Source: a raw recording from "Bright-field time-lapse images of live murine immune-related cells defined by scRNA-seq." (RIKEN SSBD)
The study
The depositors filmed single live mouse cells in bright field (Nikon Ti2-E inverted microscope, 20x objective), then isolated each with an automated cell picker and assigned its type by single-cell RNA sequencing. One set covers three cell lines (T cell, leukemia, hematopoietic progenitor); the other, to which this movie belongs, covers primary peripheral blood mononuclear cells (CD4+ T, CD8+ T and B cells).

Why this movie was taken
It is one of many single-cell recordings that pair live images with a sequencing-defined type; it was not chosen for a particular event. It shows one primary mouse CD8+ T cell. There is no fluorescent marker: grey levels are optical contrast in one focal plane and depend on focus. 30 frames, 1 min apart, 0 to 29 min. The field is 32 x 32 µm, enlarged 4x (bicubic) to 0.08 µm per pixel from 0.32 µm, so fine detail is limited. Contrast is fixed; no frames were dropped or averaged. The crop appears re-centred on the cell in each frame (inferred), so travel across the dish cannot be read. No treatment, stimulus or control is recorded; medium, temperature and substrate are unknown.

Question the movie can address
What do the cell's outline, shape and visible texture do, if anything, over 29 min?

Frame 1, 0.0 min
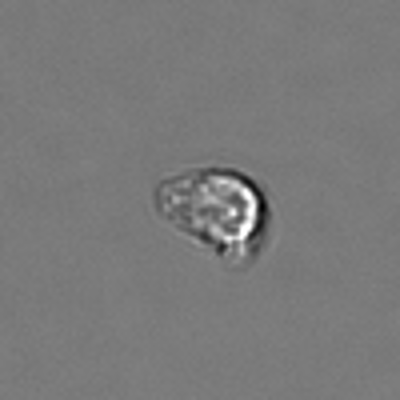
A single primary CD8+ T cell, from the cytotoxic lineage, is already polarised at the start of the movie: it is about 9 µm long and 6 to 7 µm across, rather than the near-sphere expected of a resting, suspended lymphocyte. In such cells generally, a large nucleus nearly fills a thin rim of cytoplasm, and an actin cortex under the membrane sets the shape. Actin polymerisation pushes out lamellipodia, while myosin II contraction squeezes the rear or drives blebs; together they let T cells crawl and search for antigen.

Here a rounded, strongly refractile body, probably holding the nucleus, continues into a tapering, lower-contrast lobe with granular texture, which suggests thinner cytoplasm containing organelles. A second, small, faint protrusion emerges from the rounded body's margin, and could be a bleb, a thin ruffle or a short tail. One still frame cannot say whether the broad lobe is a leading edge or a trailing uropod. In crawling T cells the centrosome usually lies behind the nucleus, in the uropod (PMC4386920), so a granular lobe next to a nuclear body may well be a rear. The inner bright spots may be chromatin, organelles or focus effects.

The outline is continuous, with no visible swelling or fragmentation, consistent with an intact cell. No stimulus is recorded, so any activity cannot be assigned to antigen recognition.

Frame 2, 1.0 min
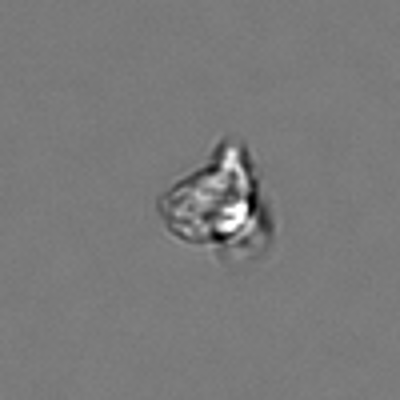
The CD8+ T cell is crawling while it reshapes. In one minute its centre moves about 4 µm, read against faint background texture that stays in place as the crop follows the cell. It moves away from the granular lobe, so that lobe trails at this step and is probably a uropod, while the refractile, probably nuclear body leads. This is the usual order in T cells, whose centrosome and mitochondria gather at the uropod (PMC4386920, PMC13503823). One step cannot exclude passive drift.

The smooth, rounded side of the body has drawn out into a narrow, highly refractile projection about 2 to 3 µm long, leaving the cell roughly triangular. Lymphocyte actin networks generally turn over in seconds to tens of seconds, fast enough for this. The point stands roughly at right angles to the movement, so it is probably a sideways pseudopod rather than a tail; its brightness suggests a thick or raised structure.

The faint protrusion has widened into a thin, rounded lobe with few visible granules on the advancing side, which fits a leading ruffle or bleb. The bright rim has condensed into a patch beside it, perhaps where contents are compressed.

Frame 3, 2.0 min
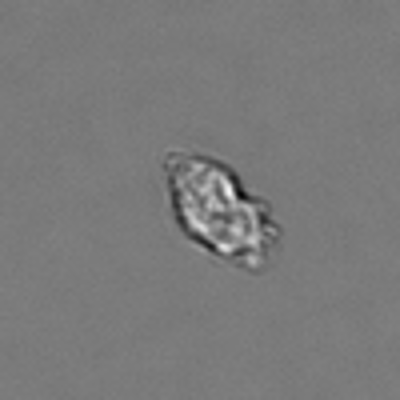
The CD8+ T cell has advanced about 9.5 µm in one minute, nearly its own length, while stretching from a triangle into an elongated form about 12 µm long and 7 µm wide. Its heading has turned by roughly 45°, toward the side that carried the faint lobe, so that lobe probably marked a new leading edge. Almost the whole cell now lies on fresh ground.

The leading end bears several small, irregular protrusions, consistent with ruffles or small blebs pushed by actin. The opposite end tapers to a thin, low-contrast tip that lies close to where the previous front had been, as a uropod drawn along behind the body would.

The narrow projection is gone, which makes it a short-lived sideways extension, retracted within a minute. The very bright patch has also gone and the texture is more even, as if the cell had spread flatter, though tilting or a focus change could do the same. One flank is indented, dividing the body into two broad lobes; local actomyosin contraction could produce this, or cytoplasm may have flowed forward beyond the indentation.

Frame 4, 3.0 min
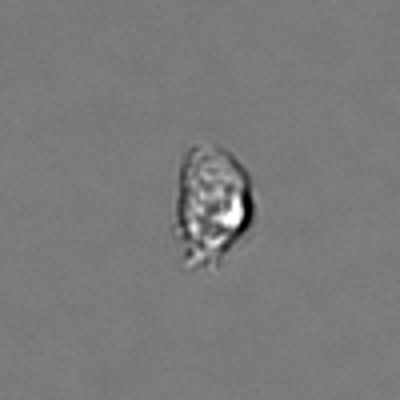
The CD8+ T cell keeps its two unlike ends as it crawls a further 6 to 7 µm, so its polarity outlasts its minute-to-minute shape changes. Its long axis has swung by roughly 40°, but its heading turned by only about 15°, so the body realigned around a fairly steady course. Including protrusions, it has shortened from about 12 to 10 µm and remains 6 to 7 µm wide. Its rear moved farther than its front, as expected when the back is drawn in.

The small protrusions remain at the leading end, now as a few narrow, finger-like strands 1 to 2 µm long, while the smooth, thin, low-contrast end trails. Strands at the front fit actin-driven ruffles or spikes; cytotoxic T cells in other work show spiky lamellipodia at the leading edge (PMC7028084). Retraction fibres fit poorly, because they would be left behind a cell and not carried ahead of it.

The indented flank has filled out into a convex bulge backed by a strongly refractile patch. Probably a local constriction relaxed and the nucleus or cytoplasm moved into that side, thickening it, although tilt could also brighten one edge.

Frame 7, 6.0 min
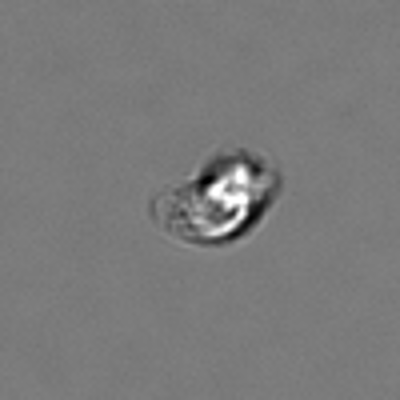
The CD8+ T cell crawls about 19 µm in three minutes, turning gradually by some 65° and steering with a changing leading end. It first smoothed into an even oval, its strands replaced by a thin ragged fringe at the same, leading end. By 5 min that end carried a knobbed, vesicular-looking lobe about 3 µm long on a narrowed neck, and the body had rounded. In the next minute the body moved about 6 µm in the direction the lobe pointed, so the lobe was a forward pseudopod or a large leading bleb rather than a tail.

Now a short, faint cap remains ahead, with the strongly refractile mass close behind it, as if nucleus and cytoplasm had followed through the neck; tilt or lifting could also brighten the mass. The neck suggests local actomyosin constriction behind the protrusion.

The thin, granular lobe at the opposite end lies on ground the cell had already covered. It is therefore cytoplasm trailing behind, probably an organelle-bearing rear, and not a lamellipodium spreading outward. The same end has led throughout these minutes, although its form changed each time.

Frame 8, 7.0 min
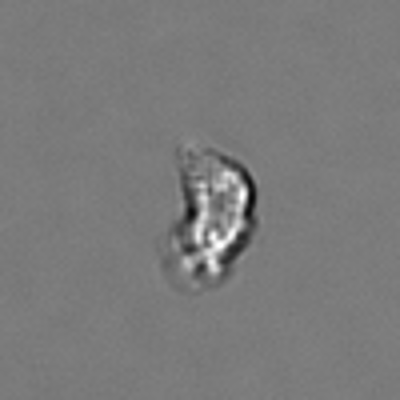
The CD8+ T cell makes a sharp turn of about 75° and keeps crawling, moving about 8 µm in a minute as it elongates from about 10 to 12 µm. A broad, faint, rounded veil about 5 µm across now spreads from the leading end, beyond shallow indentations on both flanks. Actin-driven ruffling or blebbing past a zone of actomyosin contraction would fit. The earlier leading cap pointed well away from the new course, so the front was either swung round or replaced by a new one on a neighbouring side; minute sampling cannot separate these.

The opposite end narrows to a thin, granular tip that trails. Its texture matches the granular lobe that trailed at 6.0 min, so the rear appears to have kept its identity through the turn while the front changed.

The compact refractile mass has opened into a bright outline around a greyer interior, as if the nucleus and cytoplasm had stretched along the new axis, though a focus or tilt change could also redistribute contrast. Front advance exceeded rear advance here, which accounts for the lengthening.

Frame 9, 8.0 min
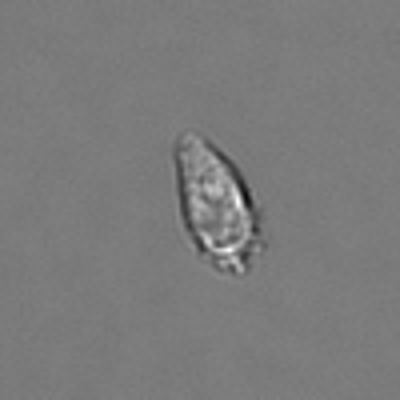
The CD8+ T cell has run straight ahead, about 9 µm in a minute, in a smooth teardrop shape with its tapered end trailing. Its length stays near 12 µm, but the flank indentations are gone, the body is about 6 µm wide, and the formerly faint rear tip is filled and sharply outlined. Front and rear advanced by nearly equal amounts, so protrusion and rear retraction were well matched over this minute. The interior is more even and less refractile, which fits a flatter, more extended cell, though a focus change could contribute.

The cell has moved so far that its rear now lies close to where the broad veil had spread. The veil was therefore filled or overrun by the advancing body and did not stay in place and fold up. The knobby tuft 1 to 2 µm long at the leading end, with a small separate-looking knob on one flank, is ahead of the old veil. It is probably a fresh set of ruffles or small blebs at the front. Veil and tuft may be alternative forms of the same protrusive leading edge.

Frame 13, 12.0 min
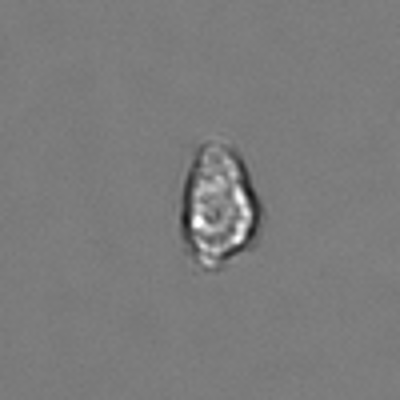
The CD8+ T cell travels about 25 µm in four minutes on a nearly straight course, pausing once, with the tufted end leading throughout. The pause came first: in the minute to 9 min it moved only about 3.5 µm and broadened into a thin-looking, angular shape about 9 to 10 µm across. Two pointed corners stood out to one side of its course, while its tuft was faint. They may be competing sideways protrusions, which would fit slower progress.

It then regained 6 to 8 µm per minute. At 10 min it was a wedge with a pale, narrow rear and a strongly refractile front drawn into forked strands; thickened, ruffling membrane would fit, though lifting or defocus could add brightness. By 11 min a deep notch indented one flank, suggesting local cortical constriction or a bulge beside it. By 12 min it had smoothed, leaving a compact ovoid about 10 by 7 µm, its leading tuft reduced to one small knob.

Strands at the bulkier, leading end argue against a uropod and against retraction fibres. The steady course and the lasting difference between the ends show polarity held for several minutes.

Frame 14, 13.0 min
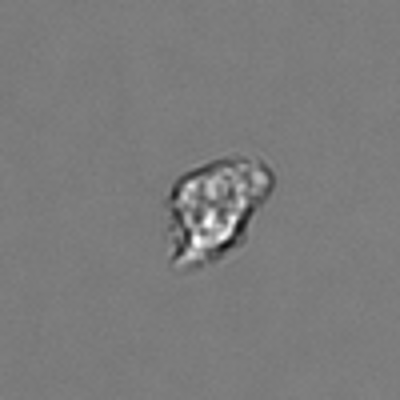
The CD8+ T cell slows and turns, moving only about 3.5 µm while its heading swings by about 70° and its body axis by roughly 40°. The single knob at its tufted, leading end has drawn out into a pointed strand about 2 µm long, aimed close to the new direction, with faint fringes on both flanks. An actin-driven spike or narrow pseudopod steering the turn would fit.

The trailing end has changed from a narrow, smooth tip to a blunt shape with one corner rounded into a lobe. That corner lies on ground the cell already occupied and directly opposite the new course, so it was not pushed out as a new front. It is probably rear cytoplasm gathering into a uropod on the new axis.

The interior now looks coarsely granular, as if organelles or chromatin lay in a thinner layer, though a focus change could do this too. The strongest refractility stays beside the leading strand, suggesting thicker material there. The slower step while the cell is broad resembles the pause at 9 min, when protrusions also pointed off course.

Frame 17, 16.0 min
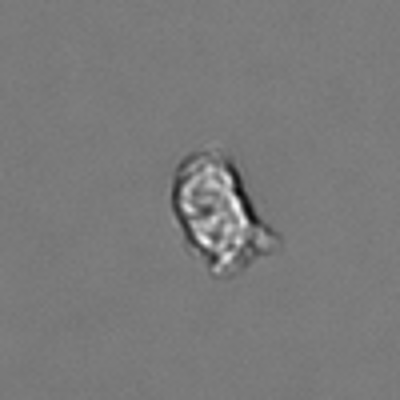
The CD8+ T cell makes two long strides and then slows, trailing and drawing in a uropod-like lobe. It moved about 9.6 µm in the minute to 14 min, reaching 12 µm in length. The rounded corner seen at 13.0 min had become a blunt, granular lobe about 3 to 4 µm long behind a neck, pointing directly away from travel. The body led, its grey interior probably the nucleus. A granular, necked tail behind the nucleus fits a uropod, where T cells gather mitochondria and endo-lysosomes (PMC13503823).

By 15 min the cell had moved another 8.4 µm; its rear advanced more than its front, and only a faint remnant of the lobe remained as the body shortened and brightened. Myosin-driven contraction of the rear would fit, though tilt could also fade it. The leading end had meanwhile widened into a layered fringe, probably ruffles.

In the last minute the cell turned by about 50° and moved only 4.4 µm. It is now a compact oval about 10 by 7 µm, with two short protrusions at the leading end and a smooth, thin rim behind. The ends kept their identities through the turn.

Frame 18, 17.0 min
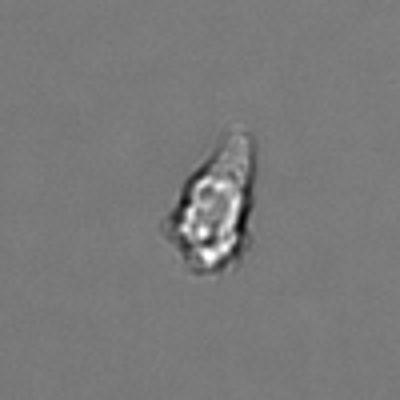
The CD8+ T cell surges forward again, about 9 µm in one minute, and stretches from roughly 10 to 12 µm. Its front advanced more than its rear, so the new tapering lobe, about 4 µm long, is cytoplasm drawn out behind the advancing body and not an extension from the thin-rimmed end. Its heading changed by only about 15°, while the body axis swung by roughly 40 to 50° into line with travel. The lobe's low contrast and fine texture suggest thin cytoplasm carrying some organelles, as in a uropod.

The bulk leads, as a refractile ring around a greyer interior, probably the nucleus. The two protrusions ahead of it have shrunk to faint fringes, and the brightest material now sits at that leading end. Actin polymerisation there, with myosin II pulling the rear along, could drive the advance, though tilt may contribute to the brightness.

This repeats the 14 min arrangement: a nuclear body in front, a narrow granular tail behind, and a long stride. It strengthens the reading of the fringed end as the front.

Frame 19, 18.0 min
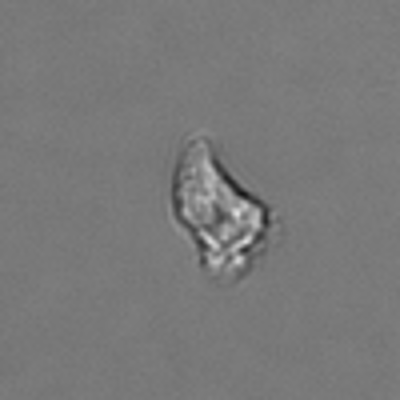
The CD8+ T cell keeps running at about 9 µm per minute on nearly the same course, with its pointed, granular end still trailing. Rear and front advanced by similar amounts, so the narrow tail of a minute ago has been carried clear of its old position. Length stays between 11 and 12 µm, and the body has bent, one shoulder bulging outward.

The refractile ring has broken up and granular texture now runs from the body almost to the rear tip, with the tail merging smoothly into the body. Contents may have spread into a flatter cell, though a focus or tilt change could contribute.

At the leading end, the faint fringes have become a knobby, low-contrast cap about 4 µm wide, set off by a narrowing and two refractile bands that converge in a V. The bands could be local actomyosin constriction or folded membrane, with the cap a group of blebs or ruffles pushed out ahead of it. This fringe-to-cap change supports the idea that the leading edge alternates between forms while the cell keeps moving.

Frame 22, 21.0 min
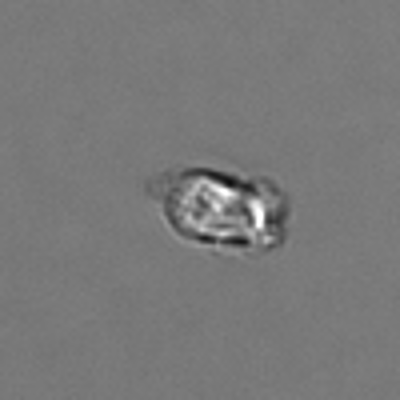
The CD8+ T cell curves through about 70° while crawling roughly 19 µm in three minutes, led throughout by its knobby end. By 19 min it was an even spindle about 11 µm long, its leading cap reduced to a pointed, refractile tip. Between 19 and 20 min its body axis swung by roughly 75°, and two knobs appeared ahead of a rounded, refractile margin. By 21 min these had given way to a broad, faint cap. The cell moved in the direction this end pointed, so the swing was active steering rather than pivoting on the spot. The cap-to-tip-to-cap sequence at the front probably reflects repeated blebbing or ruffling past a contractile cortex.

The opposite end carried a thin, granular extension at 20 min, lying largely on ground already crossed, and by 21 min this was a faint remnant. It is a trailing tail drawn out and then retracted, not a probing front.

The body is now a compact oval with bright patches inside its flanks and beside the cap, consistent with cortical contraction thickening it, though tilt could contribute.

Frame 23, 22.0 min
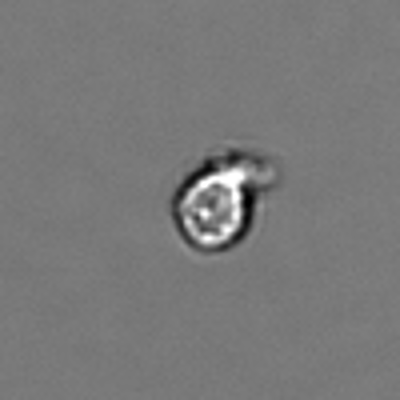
The CD8+ T cell has nearly stopped and rounded up, moving only about 2.5 µm in the minute, its shortest step so far. The smooth rear has fully withdrawn its faint remnant, and the elongated oval has become a near-sphere about 7 µm across. Actomyosin probably tightened around the cortex as adhesion or front protrusion failed. A continuous, strongly refractile rim now surrounds a greyer interior, probably mostly nucleus, which fits a thicker, more dome-like body, though a focus shift could add to the brightness.

The broad leading cap, about 5 µm wide, has narrowed to a single knobby lobe 2 to 3 µm long beside a bright, tapered shoulder, with small bumps along the adjacent flank. The knob sits almost exactly where the cap lay a minute earlier, while the body has shifted sideways by a small amount. The former front thus seems to have collapsed in place, its membrane gathered by contraction at its base.

The small shift is about 70° away from the previous course. Stalling, rounding and loss of the old leading edge together suggest that polarity is being reset.

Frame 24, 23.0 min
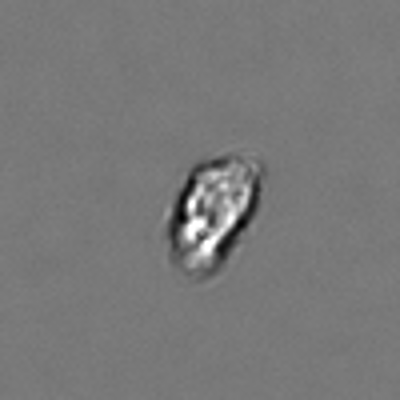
The CD8+ T cell bursts out of its rounded state in a new direction, moving about 11 µm in one minute, its longest step so far, and leaving its former ground completely. It heads almost directly away from the knob and about 115° from the course it held before rounding. The side that led at 21.0 min therefore now trails: the cell has probably repolarised, with the old front converted to a rear. A very tight turn within the minute could look similar.

The near-sphere is now an oval about 11 µm long and 7 µm wide, and its continuous refractile rim has opened into coarse granular texture, as if the contents lay in a flatter body, though focus may contribute.

The knob has been drawn into a broad, granular trailing end with a faint thin margin. The leading side, smooth a minute ago, has narrowed into a pale cap about 3 to 4 µm wide, bordered by two strongly refractile patches. This resembles the constricted leading cap at 18.0 min, and fits a bleb or ruffle pushed out past a contracted cortex.

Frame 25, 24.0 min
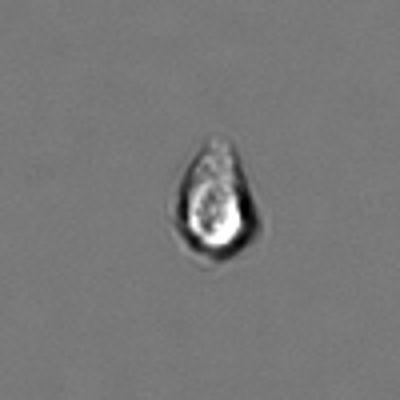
The CD8+ T cell holds its new polarity, crawling another 7 µm as it changes from a coarse oval to a teardrop. The broad granular end has narrowed into a low-contrast, tapering lobe that trails, and the body leads. Near the leading end it has gathered into a strongly refractile ring around a greyer interior, probably the nucleus. Cortical contraction around the granular rear could have squeezed nucleus and cytoplasm forward, though tilt or focus could add to the ring's brightness. Rear and front advanced about equally, so length stays near 10 to 11 µm and this is redistribution within a moving cell.

The pale leading cap is gone, leaving a blunt, thick front with a slight corner and only a faint fringe. Its loss within a minute fits a bleb or ruffle filled by the advancing body.

The axis swung by only about 20 to 30°, so the ends can be matched. Nuclear body ahead and tapering granular lobe behind repeats the arrangement at 0 and 17.0 min, which supports a uropod over a pseudopod. The cell re-established it within two minutes of rounding.

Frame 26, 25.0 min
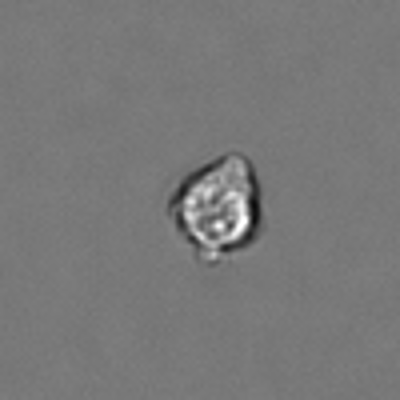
The CD8+ T cell slows to about 5 µm in the minute and draws in its tail, probably as cortical tension pulled the lobe's cytoplasm back into the body. Without protrusions, the cell has shortened from about 10 to 8 µm and widened slightly to 7 to 8 µm. The trailing lobe has become a short, blunt, smooth-edged tip tilted by roughly 20 to 25°. The strongly refractile ring has dimmed and its interior now shows coarse patches and one bright spot. These could be chromatin or organelles coming into view as the thick mass spreads out, though a focus change could do the same.

On the advancing side, a knob about 1 µm across has emerged on a narrow base, and a small pointed spur projects from one flank. The cell's course runs between them. A bleb or small ruffle would fit the knob, and it appears where the leading cap vanished a minute ago, so this side protrudes repeatedly. Two small protrusions in different directions, with a slower step, suggest a front that is no longer well focused.

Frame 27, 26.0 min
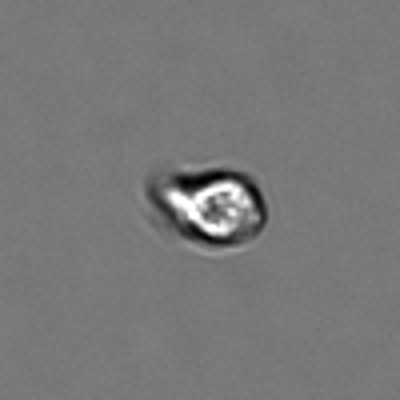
The CD8+ T cell veers by about 65° and pushes a narrow, bright stalk into new ground, moving only about 3.5 µm in the minute. The stalk is 2 to 3 µm long and strongly refractile; with it the cell measures about 10 µm by 7 µm. It points along the cell's movement and extends beyond the previous outline, from close to where the flank spur stood. It is therefore better read as a narrow, thick or raised pseudopod grown from that spur than as a uropod squeezed out at the rear.

The nucleus probably stays in the rounded body: a thick, bright ring again encloses a grey, patchy interior, while the end opposite the stalk is a thin, granular margin that trails. Thickening or partial lifting would fit, but the pale fringe now around the cell suggests that a focus shift adds to the contrast.

The knob is gone, so of the two small protrusions at 25.0 min only the spur grew. The stalk recalls the bright, short-lived projection at 1.0 min, which also appeared during a short step.

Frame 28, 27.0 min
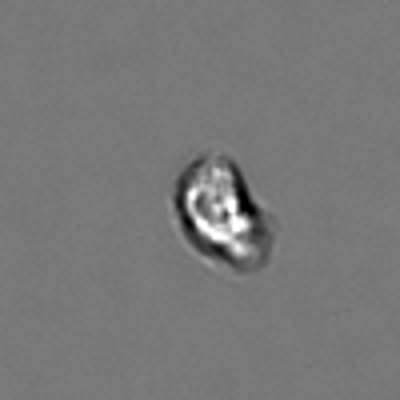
The CD8+ T cell abandons its stalk and sets off on a different course, moving about 6 µm after a turn of roughly 115°. The cell has left the ground where the stalk stood, so the stalk was withdrawn completely within a minute and was an exploratory extension rather than a lasting front or tail. Overall length stays near 10 µm and width near 7 µm, which points to redistribution more than net growth.

A faint, rounded cap about 4 µm wide now marks the advancing side. The refractile ring has stretched along the new axis, leaving two bright patches beside the cap, where one flank is indented. Actomyosin constriction at the cap's base, with membrane blebbing or ruffling beyond it, would fit, as at 18.0 min.

The opposite, trailing end is again granular and less refractile, probably organelle-bearing cytoplasm behind the nucleus. The stalk did not simply turn into the cap, because the cell moved sharply away from the stalk's direction; a new front most likely formed on another side. This is the second abrupt change of direction in the last five minutes.

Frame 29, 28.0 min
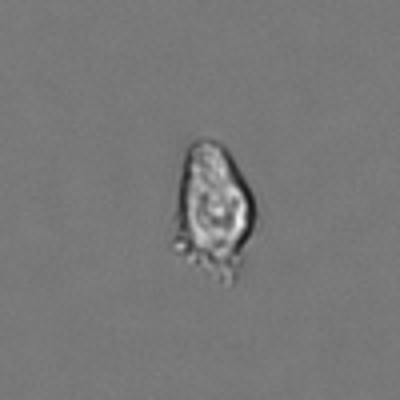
The CD8+ T cell speeds up to about 8 µm in the minute as it relaxes into a smoother, apparently flatter teardrop, with a ragged tuft at its leading end. Its heading and axis each changed by only about 20°, so the ends can be matched: the granular rear has lengthened into a blunt, finely textured lobe, and the leading cap has given way to several thin strands 1 to 2 µm long and a round knob about 1 µm across. This repeats the veil-to-tuft change at 8.0 min, again while the cell was moving fast. It supports one leading edge that alternates between broad and ragged forms, probably ruffles, spikes or small blebs. Retraction fibres fit poorly at the front.

The flank indentation has filled out and the bright patches have dimmed, as if constriction at the cap's base eased and cytoplasm spread along the cell, though sharper focus may contribute. The patchy grey interior behind the tuft is probably the nucleus. Total length, including strands, rises from about 10 to nearly 12 µm, because the front advanced slightly more than the rear.

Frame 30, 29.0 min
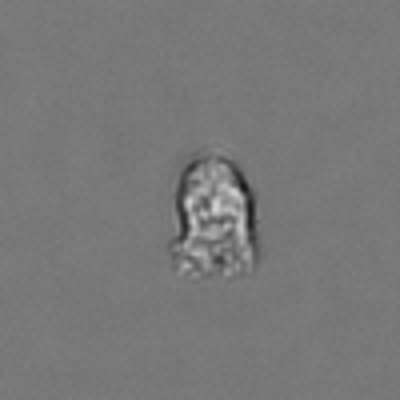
The CD8+ T cell slows to about 3.5 µm in the last minute, drawing in its rear while its leading edge spreads into a wide skirt. Its axis barely turned, so the ends can be matched well: the tapering rear lobe became a blunt dome, and the leading strands and knob gave way to a granular fringe about 6 µm wide and 2 to 3 µm long. Total length fell from nearly 12 to about 10 µm, as the rear advanced more than the front. Cortical tension at the rear would fit.

The skirt lacks the sharp outline of the body, which fits thin ruffles or clustered small blebs at the front. This tuft-to-skirt change strengthens the idea of one leading edge alternating between forms, and its width fits a ruffling front rather than a uropod. The interior is coarser and crossed by a dark band, perhaps nuclear folding or focus.

Over 29 min, the cell covered about 190 µm of path, ending about 150 µm from its start, at a median of 6 to 7 µm per minute. It reshaped at every step, without visible division or fragmentation.

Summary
This primary CD8+ T cell crawled for 29 min, reshaping at every step. Faint background texture that stays in place shows a path of about 190 µm and a net shift of about 150 µm, with a median of 6 to 7 µm per minute (range 2.5 to 11). In T cells generally, actin polymerisation pushes the front while myosin II contracts the rear and moves cytoplasm around a large, deformable nucleus. That balance probably operated here, although neither protein was imaged.

The usual order was a ragged, capped or veiled front, a refractile and probably nuclear body, and a tapering granular rear. The cell stretched to about 12 µm on long strides (2, 8, 14, 17 min) and was compact or broad after short ones (9, 22, 25, 29 min). It turned gradually at 3 to 6 and 18 to 21 min, and sharply at 7 and 13 min. At 22 min it nearly stopped and rounded up to about 7 µm across, its leading cap shrinking to a knob in place. By 23 min it had moved about 11 µm away from that knob, so the old front became the rear. A bright stalk at 26 min pointed ahead but was abandoned by 27 min.

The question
The movie answers the question for outline and shape: the cell repeatedly elongated, compacted, indented and exchanged protrusions while crawling, without visible division or fragmentation. Most of these changes belong to stepping and turning.

Visible texture also changed, from a refractile ring around a probable nucleus (17, 24 min) to coarse granularity (23, 29 min). Whether this reflects thickness, internal rearrangement or focus is unresolved. Body axis and travel direction agreed to within about 15° at the median, which favours crawling over passive drift. A rounded CD4+ cell from the same plate barely moved after its first 7 min, but it had moved the same general way before that, as did two other CD8+ cells in the dataset. A shared cue or gentle flow therefore cannot be excluded. One cell cannot define CD8+ behaviour.

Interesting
1. Stride and shape are linked: the longer the step, the longer the cell at its end (rank correlation about 0.6 over 29 steps). This fits the elongation-contraction cycle described for lymphocytes (PMC4865483). Confidence is moderate. Membrane, F-actin and myosin II imaging every 2 to 5 s, with and without myosin II inhibition, would show whether protrusion or rear contraction sets the stride.

2. The leading edge alternates between veils or caps and ragged strands (7 to 8, 18 to 21, 27 to 29 min). That it leads is well supported; whether it ruffles or blebs is not. Cytotoxic T cells make spiky lamellipodia, and balloon-like leading blebs when Arp3 is reduced (PMC7028084). F-actin and membrane labels would separate these.

3. The cell stalled, rounded and left in a new direction at 21 to 23 min, apparently turning its old front into a rear. Confidence is moderate because a tight turn could fit between frames. Microtubules normally stabilise T cell polarity and their loss brings blebbing with frequent turning (PMC2808253); following the centrosome and phosphorylated ERM proteins through such stalls would test for true reversal.

